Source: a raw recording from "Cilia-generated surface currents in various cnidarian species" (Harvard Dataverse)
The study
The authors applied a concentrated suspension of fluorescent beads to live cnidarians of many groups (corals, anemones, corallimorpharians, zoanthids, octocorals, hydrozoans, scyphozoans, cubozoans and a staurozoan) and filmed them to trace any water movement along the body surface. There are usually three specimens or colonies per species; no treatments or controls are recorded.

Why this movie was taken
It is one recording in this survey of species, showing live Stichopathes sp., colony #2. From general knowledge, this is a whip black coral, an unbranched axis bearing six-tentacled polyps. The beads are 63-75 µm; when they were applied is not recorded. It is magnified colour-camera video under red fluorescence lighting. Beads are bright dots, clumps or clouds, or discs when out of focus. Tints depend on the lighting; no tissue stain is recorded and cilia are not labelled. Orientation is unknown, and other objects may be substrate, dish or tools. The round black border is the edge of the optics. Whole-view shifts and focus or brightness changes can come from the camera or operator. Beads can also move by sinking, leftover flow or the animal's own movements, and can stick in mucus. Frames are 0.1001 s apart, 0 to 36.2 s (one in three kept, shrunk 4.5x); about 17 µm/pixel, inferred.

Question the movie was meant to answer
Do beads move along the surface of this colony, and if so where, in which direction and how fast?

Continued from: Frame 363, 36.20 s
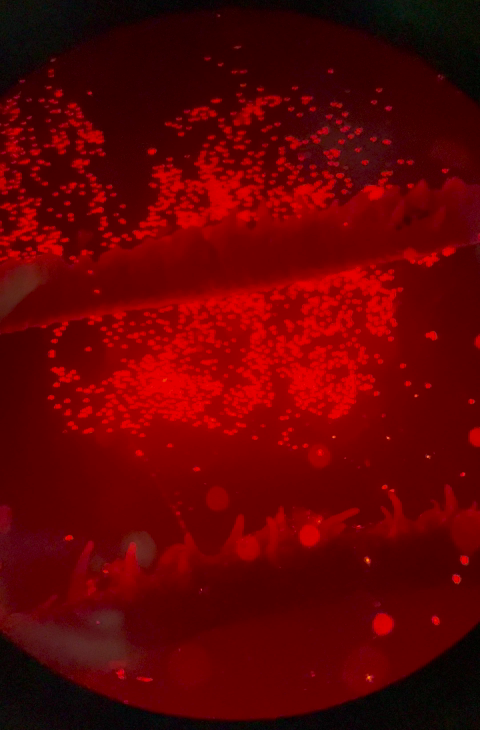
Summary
Stichopathes carries a thin living sheath with six-tentacled polyps on a horny axis, and its first length in this view moves beads along that sheath. In-focus beads there follow smooth, curved paths from the first second: along the whip near the smoother edge, and along mid-whip before turning toward particular polyps, against the oblique drift of the open water. About 120 beads overlay this length at 0.00 s, 65 at 6.40 s, 39 at 11.20 s, 26 at 17.90 s and five at 36.20 s, while the bead fields beside it did not thin.

Two tests separate this from leftover flow. Loose beads jiggle with the water about 1.5 times a second, but beads moving on the tissue barely do. Open-water beads around the second length slowed from about 0.5-0.65 to 0.2 mm/s, whereas the stream near the smoother edge rose from about 0.08 to 0.2 mm/s and held until beads ran out near 24 s. Beating epidermal cilia are the likely engine: they are documented in Stichopathes, with near-surface flow averaging 0.34 mm/s (PMC13319206). They are not visible here and were not inhibited.

Around the second length, beads crossed without following the tissue. Its tentacles stayed extended without visible strokes, withdrawal or certain capture.

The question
Yes, on the first length. Near the smoother edge, beads moved along the whip and converged on that edge; single beads followed over long stretches averaged 0.12-0.24 mm/s. In mid-whip, beads ran along the axis at about 0.1-0.16 mm/s, then turned toward the polyp-bearing edge and climbed at about 0.03-0.1 mm/s, slowing on the polyps. Farther downstream, beads crept along the smoother edge at about 0.06 mm/s. All speeds depend on the inferred scale.

For the second length the answer is open: beads passed at water speed, probably too high to sample its surface. Colonies #1 and #3 also show beads streaming along the whip; in colony #1 some follow the whip at an angle to the surrounding drift.

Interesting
1. Transport is organised around polyps. Beads repeatedly turned at the same place toward one polyp, and a clump grew on its neighbour's outer tip between 0.00 and 14.20 s. In Stichopathes, ciliary flow moves up toward the mouth and outward to the tentacles (PMC13319206), which fits. Whether beads were headed for ingestion or shedding is unknown; confidence in the pattern is high and in its purpose low. Repeat with food-coated and plain beads, close enough to see the mouths.

2. The smoother edge is a collection site. Beads arriving along the whip built a cluster there between 3.80 and 11.20 s that persisted to the end. Mucus could bind them, or they may lodge beneath the whip. On the polyp-free side of this genus, flow runs toward the colony tip (PMC13319206); recording which end is the tip would test whether this stream is the same. Ciliary-inhibited whips and bare skeletons in still water would show whether the tissue drives it.

3. A fine thread from a second-length tentacle held its upstream position and carried specks throughout. Tethered mucus is plausible, a thin tentacle extension or debris less so. A speck beside a long tentacle's tip nearly stopped for several seconds, then crept away, so feeding is unproven. Mucus stains and higher magnification would help.

